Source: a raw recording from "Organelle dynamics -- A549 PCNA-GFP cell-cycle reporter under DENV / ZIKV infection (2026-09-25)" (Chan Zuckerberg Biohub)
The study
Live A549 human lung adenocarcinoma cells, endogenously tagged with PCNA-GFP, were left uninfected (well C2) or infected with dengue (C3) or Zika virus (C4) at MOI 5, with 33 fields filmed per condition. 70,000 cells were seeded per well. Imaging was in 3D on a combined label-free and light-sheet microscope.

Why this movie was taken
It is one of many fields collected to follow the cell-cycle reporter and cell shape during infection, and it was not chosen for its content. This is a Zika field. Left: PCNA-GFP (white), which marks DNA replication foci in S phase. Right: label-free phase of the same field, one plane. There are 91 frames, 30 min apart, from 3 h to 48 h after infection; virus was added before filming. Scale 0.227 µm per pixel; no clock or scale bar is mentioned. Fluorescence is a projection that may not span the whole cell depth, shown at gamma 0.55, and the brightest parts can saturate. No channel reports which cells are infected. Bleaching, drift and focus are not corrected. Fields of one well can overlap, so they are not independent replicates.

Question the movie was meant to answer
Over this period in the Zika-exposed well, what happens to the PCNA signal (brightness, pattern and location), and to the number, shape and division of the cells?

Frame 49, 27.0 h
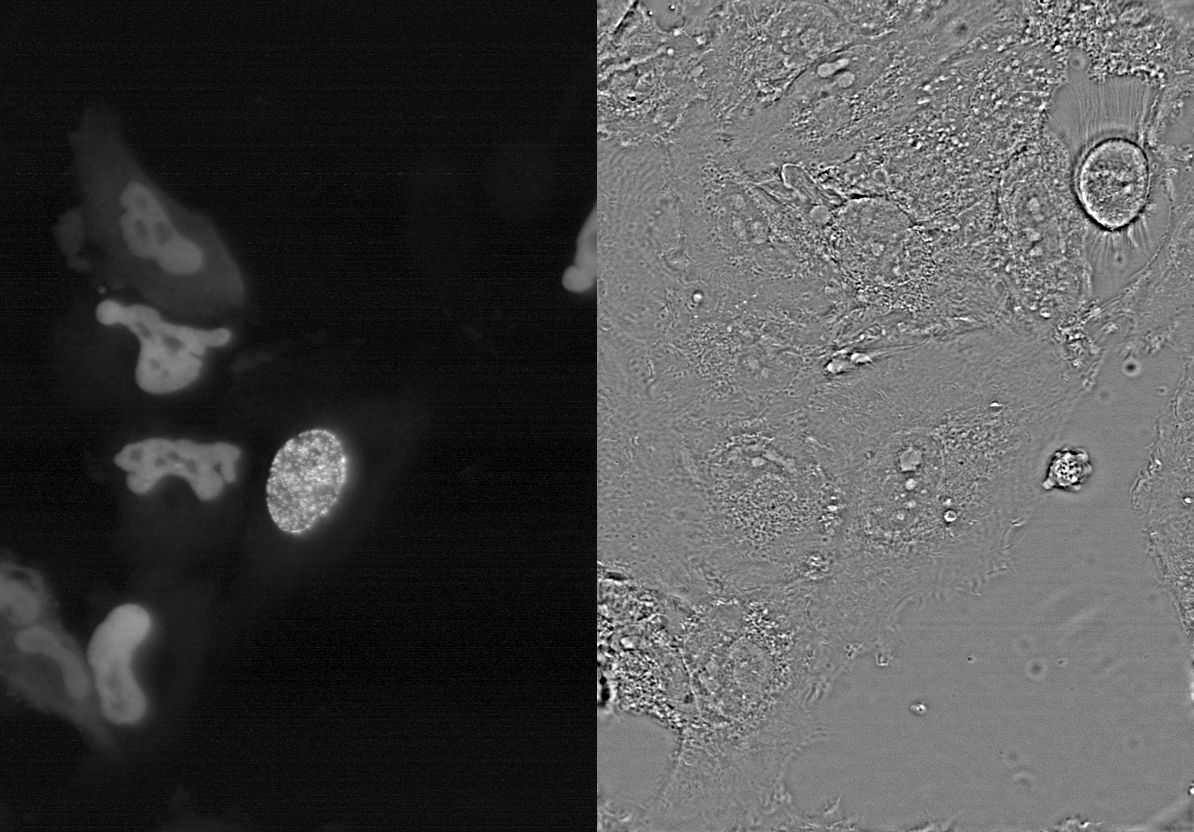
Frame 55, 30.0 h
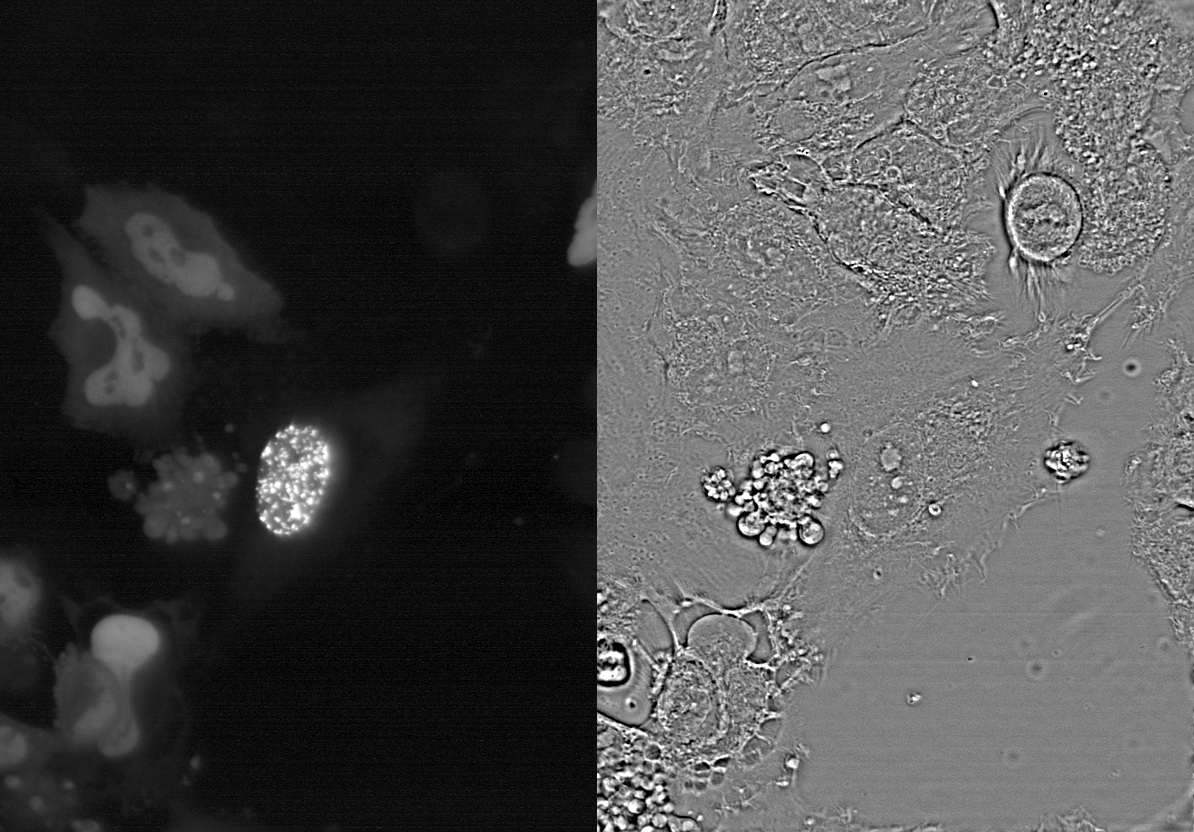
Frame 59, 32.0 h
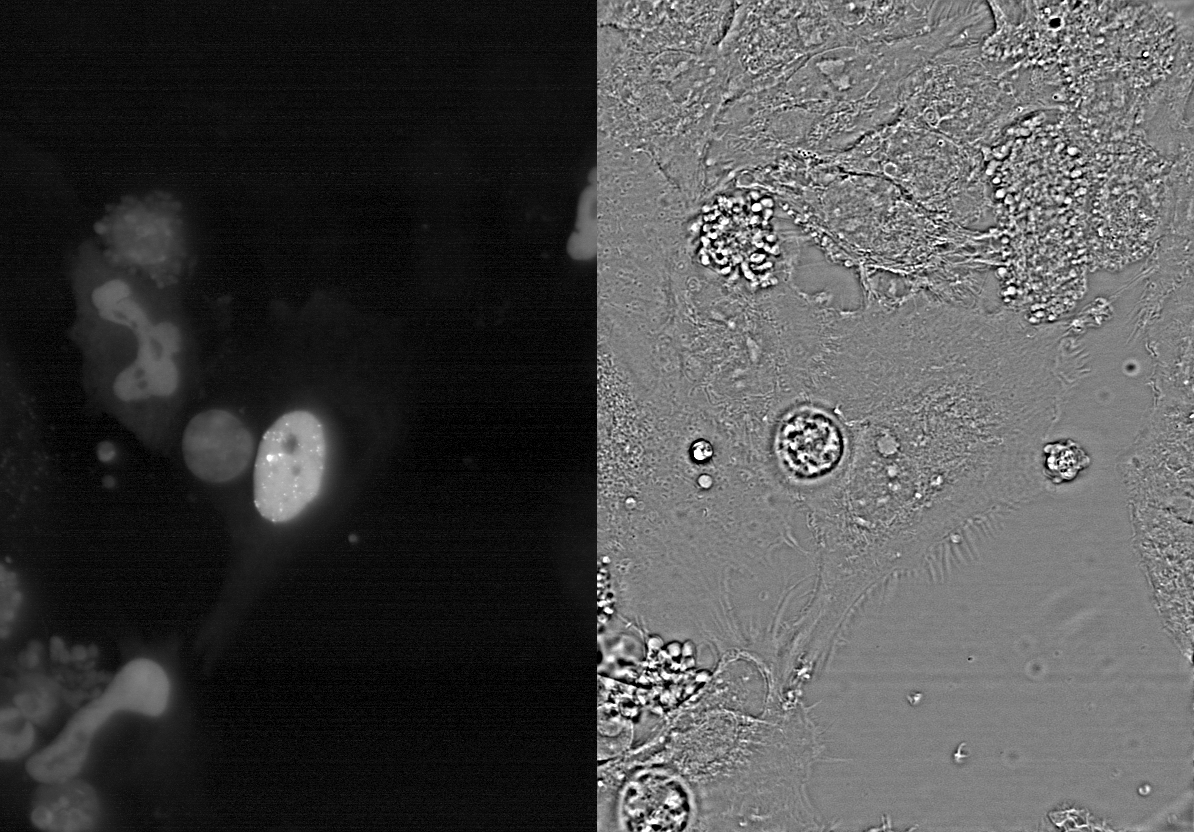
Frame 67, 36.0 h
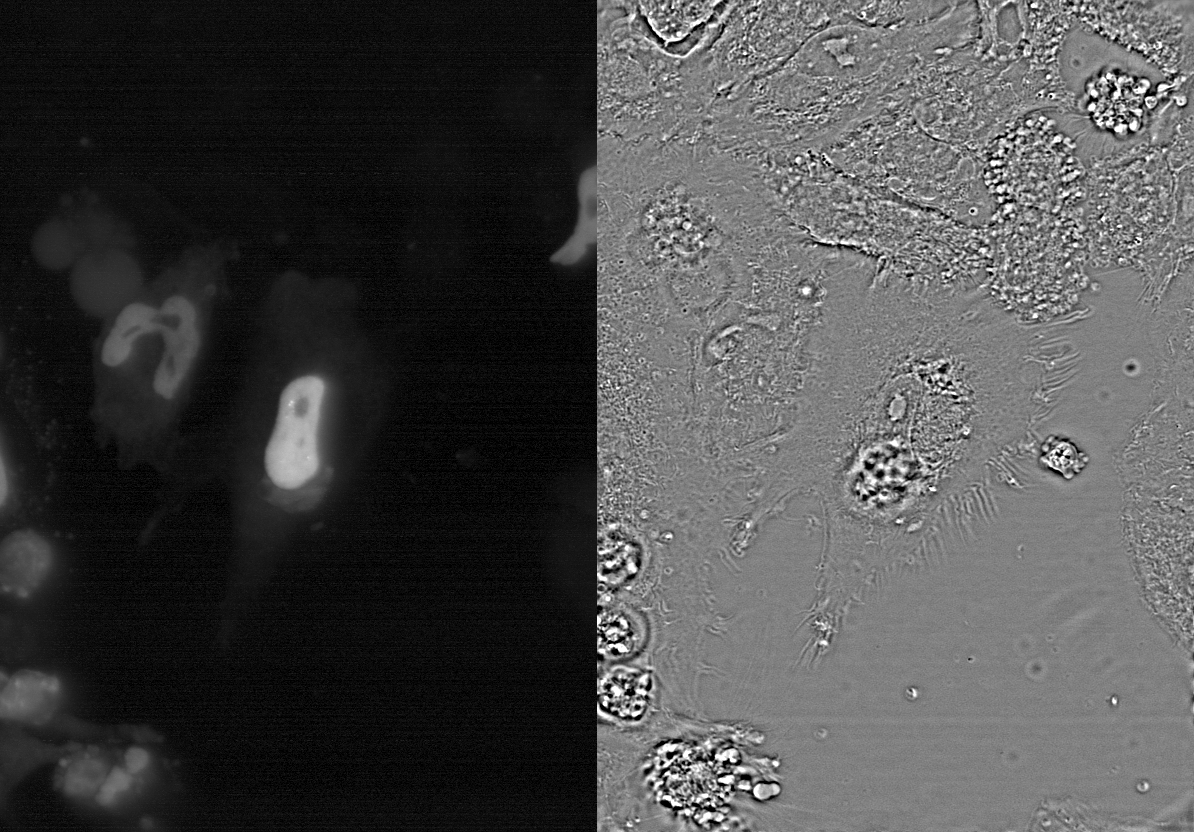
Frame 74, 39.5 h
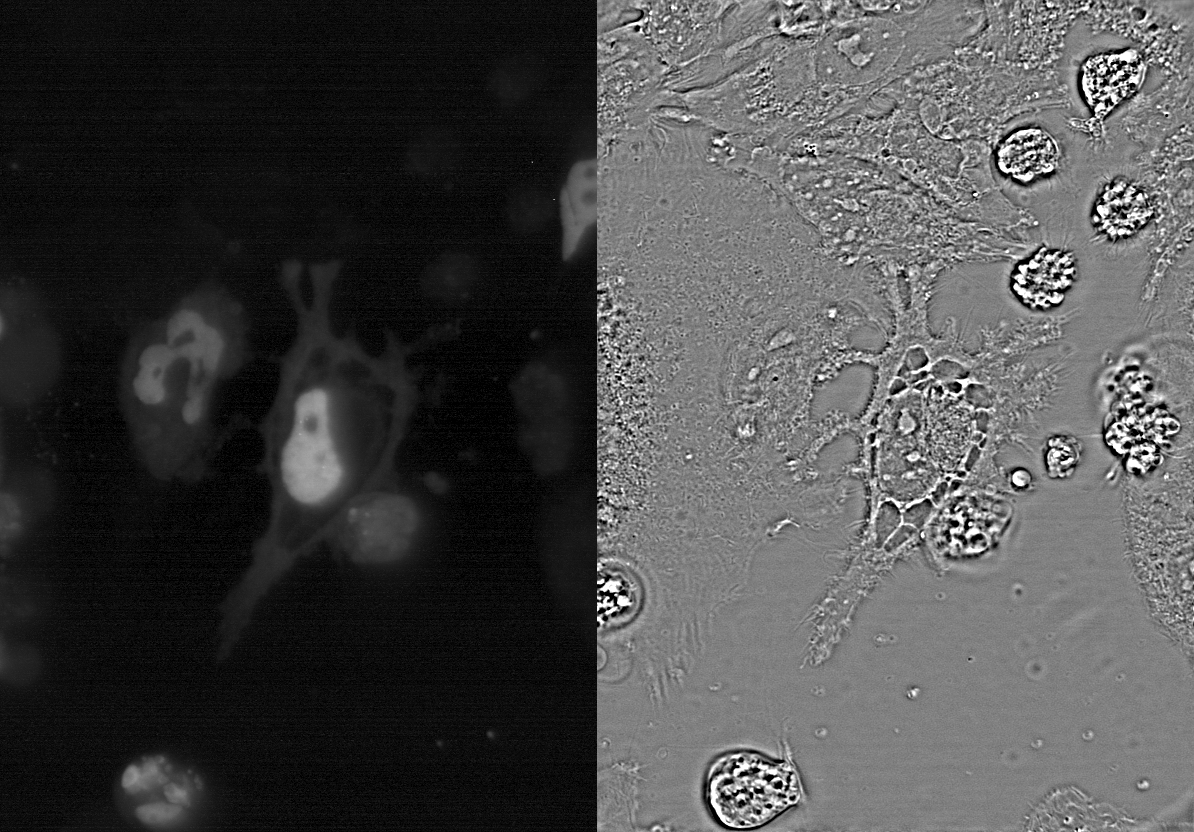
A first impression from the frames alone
Three non-dividing cells lose nuclear confinement of PCNA within about 2.5 h of each other, and one never regains it. Seen: between 25 and 27.5 h the cytoplasmic PCNA share roughly doubles or triples within about an hour in each cell (values in the notes). Nuclei dim but keep their outline and nucleoli, so this is not mitosis. The cells include G1 daughters of two mothers and one G2 cell, so one cell-cycle stage does not explain it. Two collapse about 5 and 8 h later. The third still has cytoplasmic PCNA at 48 h, about 20 h on. Established: ordinary interphase envelope ruptures usually reseal and re-import their contents quickly, and dengue and Zika alter nucleoporins (PMC7354628). Inference: a lasting fall in the steady-state nuclear/cytoplasmic ratio suits altered pore import or retention, or repeated rupture, better than a single repaired tear. Near-synchrony could reflect a shared stage of infection, but n = 3.

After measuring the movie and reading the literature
Zika-well nuclei suddenly leak PCNA without dividing
In a Zika-exposed well, four cells in two of three fields viewed suddenly spilled a normally nuclear protein into their cytoplasm without dividing, as a torn nuclear envelope would cause; none was noticed in two uninfected fields, but too few cells were seen to blame the virus.

The deciding tests are missing: no second nuclear reporter, rupture marker or infection marker was filmed, and frames are 30 min apart. What follows is a description of four cells, with a mechanism inferred.

PCNA is normally held in the nucleus between divisions. In this Zika field three non-dividing cells lose that confinement between 25 and 28 h. The nuclear-to-cytoplasmic ratio falls from 7.2 to 3.2 in the upper daughter, from 12-14 to 3.7 in the middle daughter, and from 11.7 to 5.1 in the G2 cell. Nuclear outlines and nucleoli persist. Much of the lost signal reappears in the cytoplasm of the two cells where this was measured, with an 11-19% shortfall. A sibling daughter does not step, and stage and background are stable.

Several measurements complicate this. Nuclei were already dimming for about 2 h beforehand, as did the sibling that never leaked. Cytoplasm rose only 1.4-fold in the upper daughter. The G2 cell was retracting by the end of its step. The claim of no recovery is too strong: the middle cell's ratio returns to 5-6.7, although its nucleus stays dim, and the G2 cell's cytoplasm clears within about 3 h.

The clearest case is in field 0355 of the same well. One of two adjacent sister nuclei almost merges with its cytoplasm by 22 h with total signal unchanged, stays so for about 4 h, and partly refills by 28.5 h. Spill followed by refilling without division is how ruptures behave in lamin-deficient cells, where recovery can be slow.

The total is four cells in two of three Zika fields, against none noticed in two uninfected fields and one dengue field. That difference could be chance (about 10% against the uninfected fields), and those fields were mostly viewed every 3 h. The detector found only one of the four real steps, so it cannot support absence. Lobed nuclei also occur in an uninfected field, and one equally lobed Zika-well daughter did not leak.

The movies are projections that may not span the cell, shown with a gamma curve. This affects absolute ratios, and a nucleus moving in depth could dim. It does not easily produce nuclear loss with cytoplasmic gain in one cell and not its neighbour, but it is not excluded.

Interphase envelope rupture is favoured (about 65%). Nucleoporin loss, reported in fixed Zika-infected cells, could slow refilling. No paper accompanies the data, and searches found no live rupture in Zika-infected cells. That infection is responsible is untested.

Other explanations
1. Pore or import failure after nucleoporin loss (24 h, Zika, Huh-7; PMC7354628). For: timing, lasting deficit. Against: steps over one to four frames, and re-concentration in 3 of 4. About 15% as sole cause; it may also slow recovery.
2. Early death-associated permeabilisation. For: two cells die about 5 and 8 h later. Against: the middle cell survives to 48 h, and the third daughter dies without a step. About 10%.
3. PCNA-specific release or export. For: only PCNA is labelled, so untestable here. Against: seen in a G2 cell and in G1 daughters alike. About 6%.
4. Rounding, focus, projection or overlap. For: G2 retraction, gradual dimming beforehand. Against: nucleus falls while cytoplasm rises in the same cell, neighbours unchanged. About 4%.
Near-synchrony: three events within about 2.5 h in one field, one at 21-22 h in another; chance is not excluded.

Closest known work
Nearest opened: PMC7354628 (passages). Fixed Huh-7 cells with Zika or dengue: TPR, Nup153 and Nup98 reduced in Zika at 24 h, distended envelope on electron microscopy, kidney-shaped nuclei cited from earlier work. Same: virus, time window, nuclear damage. Differs: fixed, no live leakage, no PCNA. Left as new: timing of sudden leakage and partial refilling in 4 single live cells, if infection is the cause.
PMC4962089 (passages): spontaneous interphase ruptures in lamin A/C-deficient cells; fast and slow recovery (half-times 13 and 67 min), deformed nuclei rupture more. Same: sudden spill, variable recovery. Differs: no virus, NLS reporter.
PMC7381349 (passages): Zika alters PML bodies, mitochondria and lipid droplets; passages found do not report leakage.
Abstracts only: PMC8657813 and PMC10329659 (rupture and repair without virus); PMC9093132 (Zika, nuclear PNKP depletion).

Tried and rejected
- Automated step detector (first version gave no output; second): it found only 1 of the 4 real steps (middle cell). Its flag at frame 38 in 0355 lies on another nucleus (x about 241, the leaking cell is near x 400), so it does not count as a detection. Its silence in controls is therefore not evidence; the control result rests on viewing.
- Control flags checked by eye where viewed: divisions, newly divided daughters, edge nuclei, neighbour overlap.
- Zika C4_0223: flags at frames 80 and 82 in dying or edge cells, not counted; two bright cytoplasms were already so at frame 1.
- 0355 S-phase cell whose cytoplasm brightens at frames 56-68: gradual, not counted.
- S-phase neighbour in main: mask fails at frames 47-51, so its stability there is by eye.
- C4_0398, C4_0226 and C2_0115 were not opened (limit of five).

